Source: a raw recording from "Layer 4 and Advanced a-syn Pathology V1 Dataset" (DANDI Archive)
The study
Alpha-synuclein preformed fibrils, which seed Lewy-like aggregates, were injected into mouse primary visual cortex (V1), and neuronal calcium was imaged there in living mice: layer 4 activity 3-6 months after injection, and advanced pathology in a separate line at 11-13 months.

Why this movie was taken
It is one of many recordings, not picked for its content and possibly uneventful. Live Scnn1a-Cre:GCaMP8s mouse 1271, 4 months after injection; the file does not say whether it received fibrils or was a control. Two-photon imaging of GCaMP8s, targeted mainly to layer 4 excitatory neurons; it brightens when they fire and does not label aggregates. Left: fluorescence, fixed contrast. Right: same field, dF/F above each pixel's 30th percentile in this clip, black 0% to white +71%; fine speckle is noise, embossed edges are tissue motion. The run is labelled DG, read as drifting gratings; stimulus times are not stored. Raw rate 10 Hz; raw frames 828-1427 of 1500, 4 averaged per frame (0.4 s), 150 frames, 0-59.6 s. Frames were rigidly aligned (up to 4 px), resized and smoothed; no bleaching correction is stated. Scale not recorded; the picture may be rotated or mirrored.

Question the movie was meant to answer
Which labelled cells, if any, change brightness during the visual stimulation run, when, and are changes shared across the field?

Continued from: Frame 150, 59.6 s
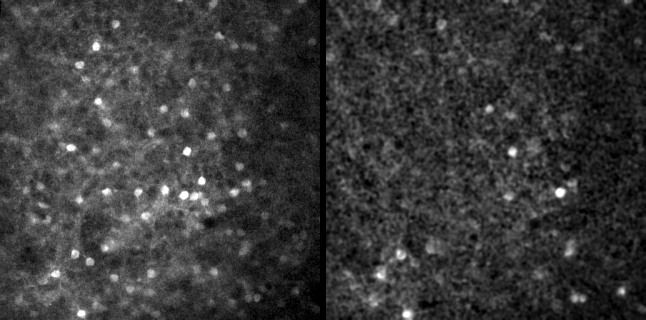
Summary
Layer 4 excitatory neurons normally receive visual input from the thalamus, amplify it among themselves and send it on to layer 2/3. Spikes let calcium in, GCaMP8s brightens, and clearance dims it. Here, the field starts near baseline, then a few neurons fire in strong, staggered bouts while most stay quiet. The central neuron is active repeatedly from about 3 to 21 s, again at 26.8-29.6 s and briefly at 30.8 s, falls silent by about 34 s and returns at 56.4 s. A second mid-field neuron fires from 14.4 s, outlasts it to about 22.4 s, and peaks again at 52.4 and 57.2 s. A low neuron bursts at 15.6-16.8 s, tapers off by 20.4 s and rises again at 59.6 s. The neuron near the dark gap becomes prominent around 40 s, pauses at 42.4 s, and fires in bouts from 44.0 s to the end, overlapping a distant cell at 44.4 s. On top of this, a diffuse signal rises and falls across the field, with peaks near 15.6, 28.0, 36.0, 40.8, 44.8, 48.0 and 52.4 s and lows near 18.8, 24.8, 31.6, 38.4, 42.4, 46.4 and 55.2 s. Most of these changes are best read as neuropil activity; clear tissue movement is confined to short stretches, chiefly 2.4, 6.8-7.2, 9.6-13.2, 14.4, 26.0 and 27.2 s.

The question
The movie answers this well for which cells and when, less well for why. Individual layer 4 neurons clearly change brightness: compact somata reach the top of the dF/F scale at 16.0 s (low neuron), 27.2 s (central neuron) and 44.4 s (near the dark gap and far across the field). Strong bouts overlap but start and end separately. Changes are also shared: the diffuse signal moves together in every part of the field, and groups of somata rise modestly with it, most widely at 52.0-52.8 s, when about 20 of 187 measured somata stand out. The shared signal scales with how strongly each patch is labelled, so it is not stray light or a detector offset, and resting somata change less than their surroundings, unlike a simple change of illumination. It tends to recur every 4.0 s, more clearly in the second half. Four other runs, from this and other mice, show the same period, so a regular stimulus cycle probably paces it. In layer 2/3 of mouse V1, neuropil responds to gratings more reliably than neighbouring somata and is correlated across at least 200 µm [PMC5519560]. Stimulus times are still needed to prove the link, nothing can be assigned to a particular grating, and the movie cannot test for a fibril effect.

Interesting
1. A few neurons dominate for many seconds, then others take over, while the shared signal keeps its own beat. Direction preference, slow network state or local hyperexcitability could choose the dominant cells. I am fairly confident of the sequence, but not its cause. Aligning repeated trials to stimulus and running records, in fibril and control mice, would separate these.

2. Several somata stay bright throughout yet rarely appear in the dF/F map. They could hold more indicator, have steadily raised calcium, or be stressed; steady firing would also be hidden by the percentile baseline. The pattern is clear, its meaning is not. Lifetime calcium imaging, and later staining for phosphorylated alpha-synuclein, could test this.

3. A thin process beside the neuron near the dark gap lights up as its bouts begin, at 44.0 and 47.2 s, and fades before the soma does, without signs of movement. It is probably that cell's neurite, clearing calcium faster than the cell body. Whether it is a dendrite or an axon is unknown. Faster imaging of the soma and the process, with a calcium-insensitive second fluorophore to exclude focus changes, would test this.

